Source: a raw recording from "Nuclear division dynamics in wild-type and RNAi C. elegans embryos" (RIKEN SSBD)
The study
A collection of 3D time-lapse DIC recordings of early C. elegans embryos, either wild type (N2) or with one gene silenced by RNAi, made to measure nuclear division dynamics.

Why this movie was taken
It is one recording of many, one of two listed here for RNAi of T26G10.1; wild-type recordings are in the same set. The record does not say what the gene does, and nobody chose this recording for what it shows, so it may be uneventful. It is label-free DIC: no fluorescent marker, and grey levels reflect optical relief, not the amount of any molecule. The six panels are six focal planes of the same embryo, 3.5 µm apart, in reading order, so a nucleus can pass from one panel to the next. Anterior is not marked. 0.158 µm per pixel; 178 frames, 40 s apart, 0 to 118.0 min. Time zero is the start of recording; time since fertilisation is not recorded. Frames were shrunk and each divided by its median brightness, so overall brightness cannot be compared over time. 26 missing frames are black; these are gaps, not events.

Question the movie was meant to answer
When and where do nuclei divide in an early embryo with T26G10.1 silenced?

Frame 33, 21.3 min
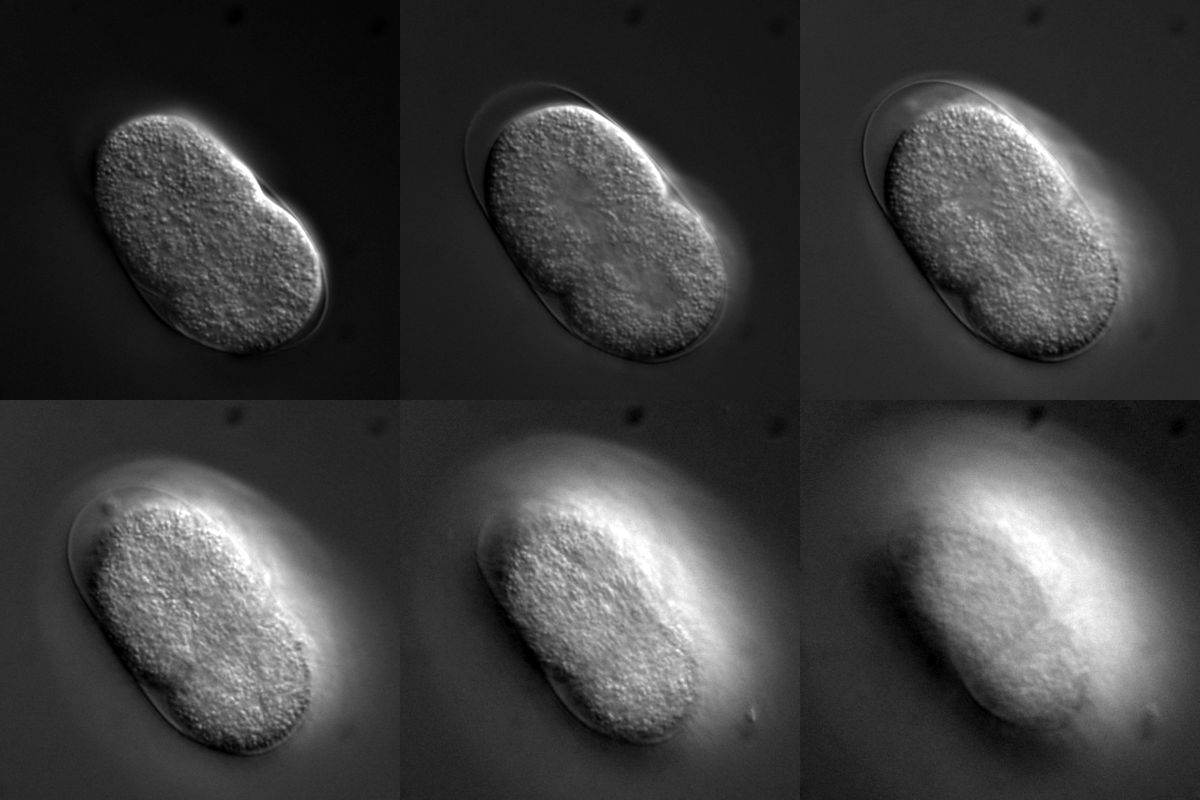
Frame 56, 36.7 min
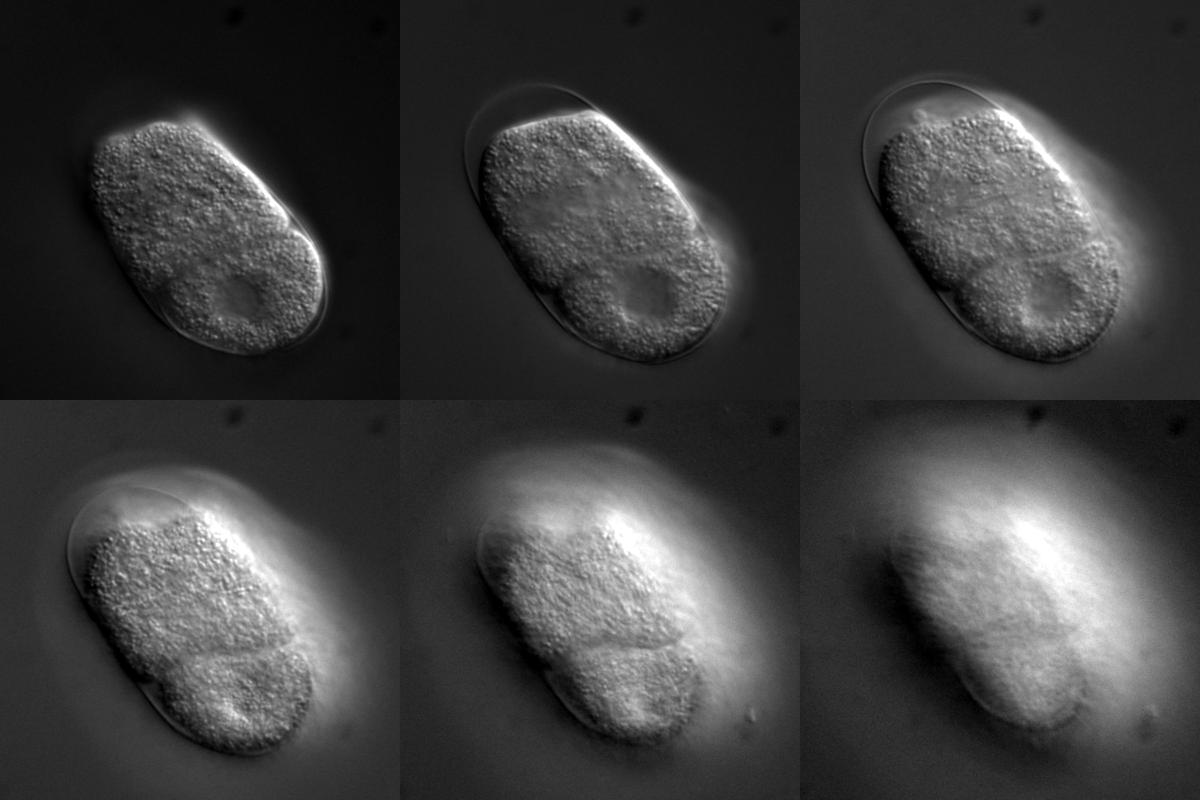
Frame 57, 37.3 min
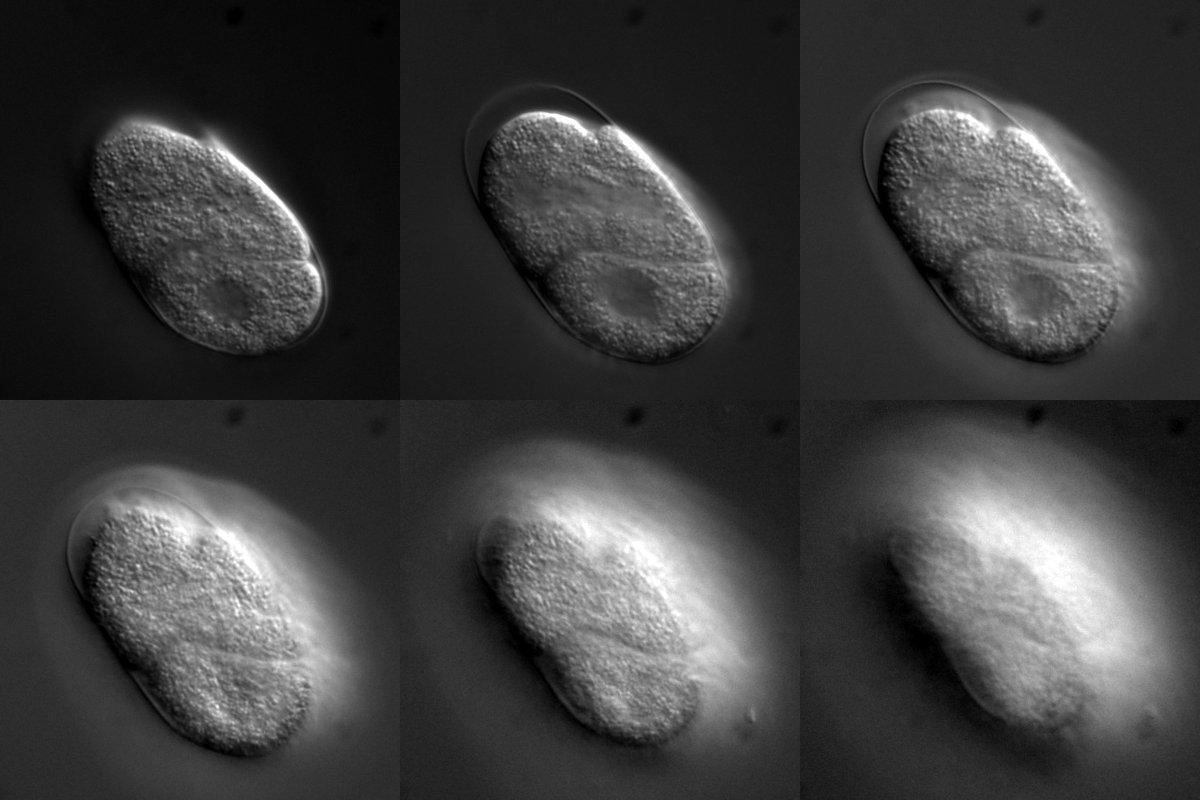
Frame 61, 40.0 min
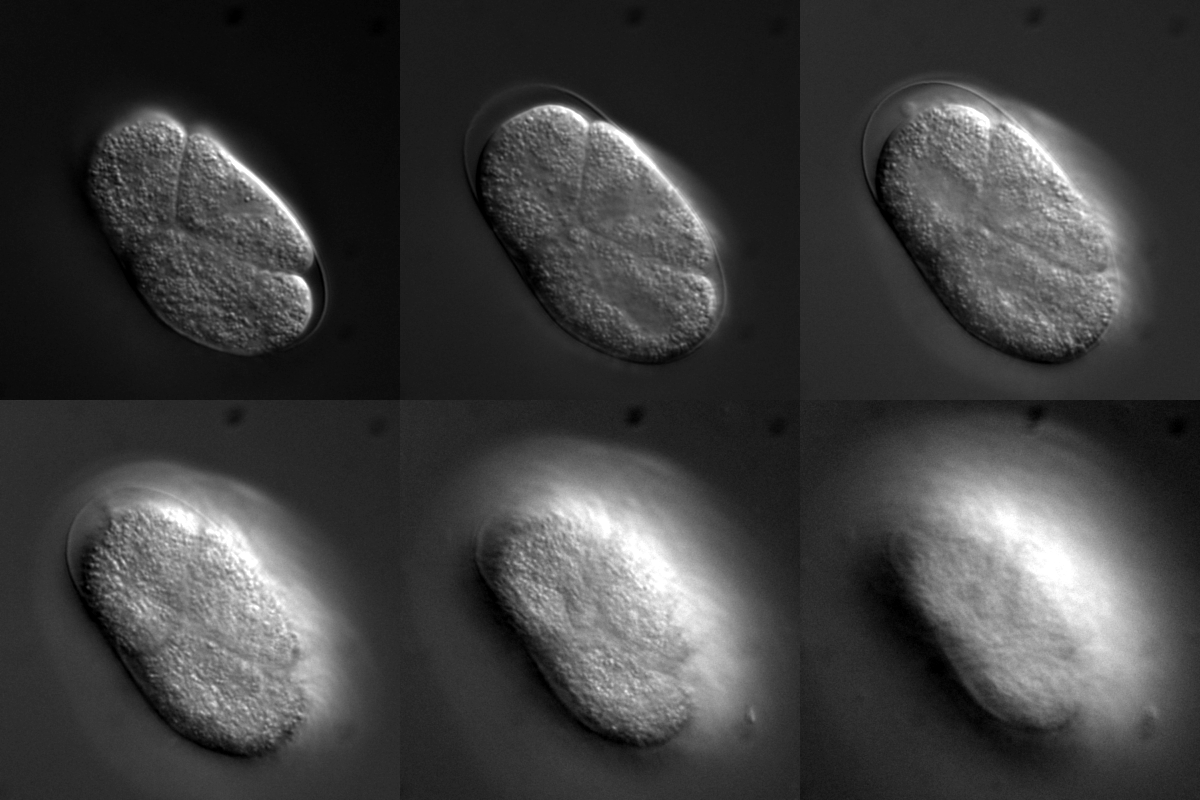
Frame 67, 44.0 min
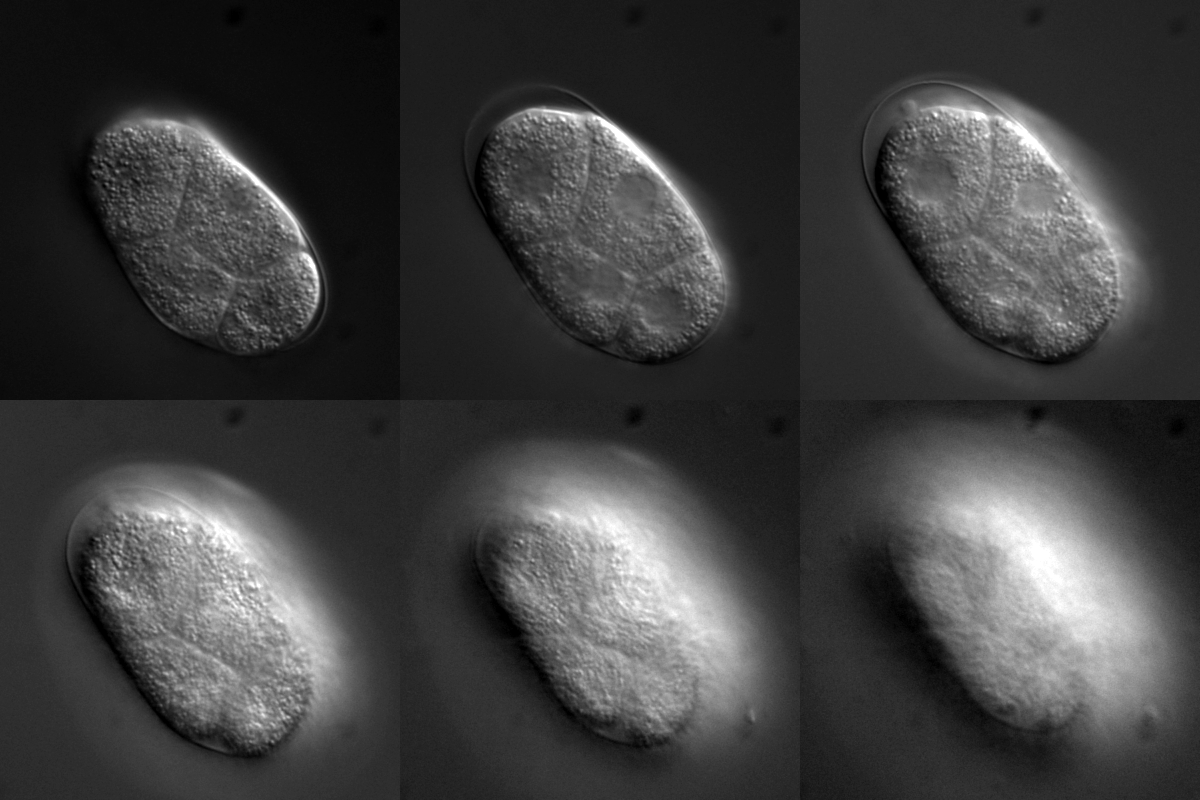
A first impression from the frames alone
P1, but not AB, rebuilds two rimmed nucleus-like bodies after the first mitosis. Seen: after the first cleavage AB rebuilds one disc, while P1 holds two granule-free, rimmed bodies, each about 5–6 µm across by the notes' estimate, clearly separate from about 27 to 32 min. Known: daughters with unmerged parental chromosome sets can carry two nuclei, but that is usually expected in both daughters (lamina disassembly work, PMC7544505). Inference: a one-sided double nucleus suggests chromatin that lagged or was enclosed only at the posterior pole, or an extra pronucleus inherited whole by P1. A large centrosomal clear zone is the main alternative. The notes report a single P1 nucleus in wild type from this set and in the second T26G10.1 recording, so this is probably an accident of this embryo rather than a gene effect.

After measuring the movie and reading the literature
Posterior cell rebuilds two nuclei, anterior cell one
In one worm embryo out of six examined, the posterior cell rebuilt two separate nuclei after the first division while the anterior cell appeared to rebuild one; a small third body resembling a pronucleus had been visible beforehand, but whether it caused the extra nucleus could not be tested.

What cannot be shown comes first. This is label-free DIC of one embryo: whether the extra bodies contain chromatin, and whether the early third body becomes the later second nucleus, are untested, because the track is lost through mitosis (frames 26-35).

What is seen is a one-sided outcome of the first division. P1 rebuilds two smooth, rimmed bodies while AB appears to rebuild one. The P1 pair is visible in merely brightened frames and vanishes together as P1 enters mitosis at about 36 min. By segmentation the two centres are at least 3.8 µm apart in 14 of 17 P1 frames, with both bodies in a single plane in 7 of 17; frames 40, 50 and 55 do not separate. The same criterion is met in 3 of 69 control frames, all isolated. As a sustained double nucleus it occurs in 1 of 6 embryos: 0 of 4 wild types and 0 of 1 sibling RNAi. One disc in AB is a judgement by eye; its numbers are incomplete, and one of three readable frames was split.

The zygote shows a possible antecedent. At 5.3 min three granule-free discs lie in one plane, the third about 3.3 µm across and 8.6-9.4 µm from the other two. It shifted about 4.4 µm in 40 s toward the sperm pronucleus and then lay beside the joined pair. It is free-standing in only two frames, and was not reliably found earlier. The sibling and two wild types show two pronuclei and no third by eye, but only the sibling covers migration.

My explanation is that a small extra pronucleus, probably maternal, kept its chromatin apart and was delivered to P1. I put the causal link at 0.55. Its small size against two nearly equal P1 nuclei speaks against it. Chromatin lagging at anaphase would give the same P1 without any extra pronucleus. Unmerged parental sets fit less well: in PMC7544505, the nearest paper I opened, paired nuclei arise in each blastomere. What remains new is the one-sidedness and the possible third pronucleus, in one embryo.

EMS and P2 each later show one nucleus by eye, so the double state lasted one cycle; ploidy is unknown.

No projection or averaging over time was used, and a per-frame brightness factor cannot split a disc; the 3.5 µm spacing could hide a bridge between P1's bodies or a second AB nucleus. Nothing ties this to T26G10.1: one of two RNAi embryos shows it. The record is silent, and the source paper was not found.

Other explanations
(1) Lagging or misplaced chromatin at first anaphase enclosed separately in P1, third body incidental: about 0.22; not excluded. (2) Maternal and paternal sets failing to merge (PLK-1/lamin type): about 0.15; against, AB looks single and that phenotype is described as paired nuclei in each blastomere (PMC7544505); a second AB nucleus hidden between planes 3.5 µm apart is unlikely but not excluded. (3) The second P1 body is a centrosome or aster clearing: about 0.03; against, rim, persistence for about 12 min, loss together with the other body, no sustained counterpart in 5 control P1 cells. (4) The third one-cell body is a centrosome clearing or vacuole: about 0.2; it lies beside the pair from frame 12, but at frame 9 is a smooth disc 8.6 µm from the sperm pronucleus. This overlaps with (1) and (2). (5) A second sperm: less likely, no multipolar division seen; not excluded. (6) One lobed nucleus cut by two planes: disfavoured by two bodies in one plane in 7 of 17 frames; a thin bridge out of plane cannot be ruled out at 3.5 µm spacing.

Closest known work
Nearest paper opened: PMC7544505 (keyword passages). Same: two nuclei per cell at the two-cell stage. Differs: paired nuclei in each blastomere, from two pronuclei, with persistent lamina. Left as new: the one-sidedness (P1 only, 1 embryo) and a possible third pronucleus before it. PMC7571700 (passages): CLS-2-depleted oocytes often fail to extrude polar bodies, a possible source of extra maternal chromatin; no one-sided double nucleus in the passages read. PMC4171520 (passages): separase in polar-body extrusion; nothing on extra pronuclei there. Not opened, abstracts only: PMC8956289 (cortical forces and merging of parental genomes), PMC1635065 (eggshell, meiotic fidelity, polar-body extrusion), PMC9126567 (human zygotes with a smaller third pronucleus).

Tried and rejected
Backward tracking of the third body before frame 8: segmentation found nothing reliable (a faint spot at frame 2 z3 by eye only). Following it through mitosis: not possible in DIC. Polar-body count: one clear in z3, a second dark spot in z4, too ambiguous. AB numeric control: incomplete, one of three readable frames split. The third-body segmentation was not repeated on the sibling; that comparison is by eye. Gene effect: not supported, 1 of 2 RNAi embryos; the search for T26G10.1 returned nothing on it. Processing artefact: the panels are raw focal planes, with no projection or averaging over time; median scaling is one factor per frame and cannot split a disc; my contrast normalisation could exaggerate edges, but both bodies are visible in merely brightened frames. The 3.5 µm spacing can hide structure between planes. Frame 49 in the P1 window, and frames 4, 7, 17, 23 and 24 earlier, are missing; 23-24 fall at pronuclear breakdown.

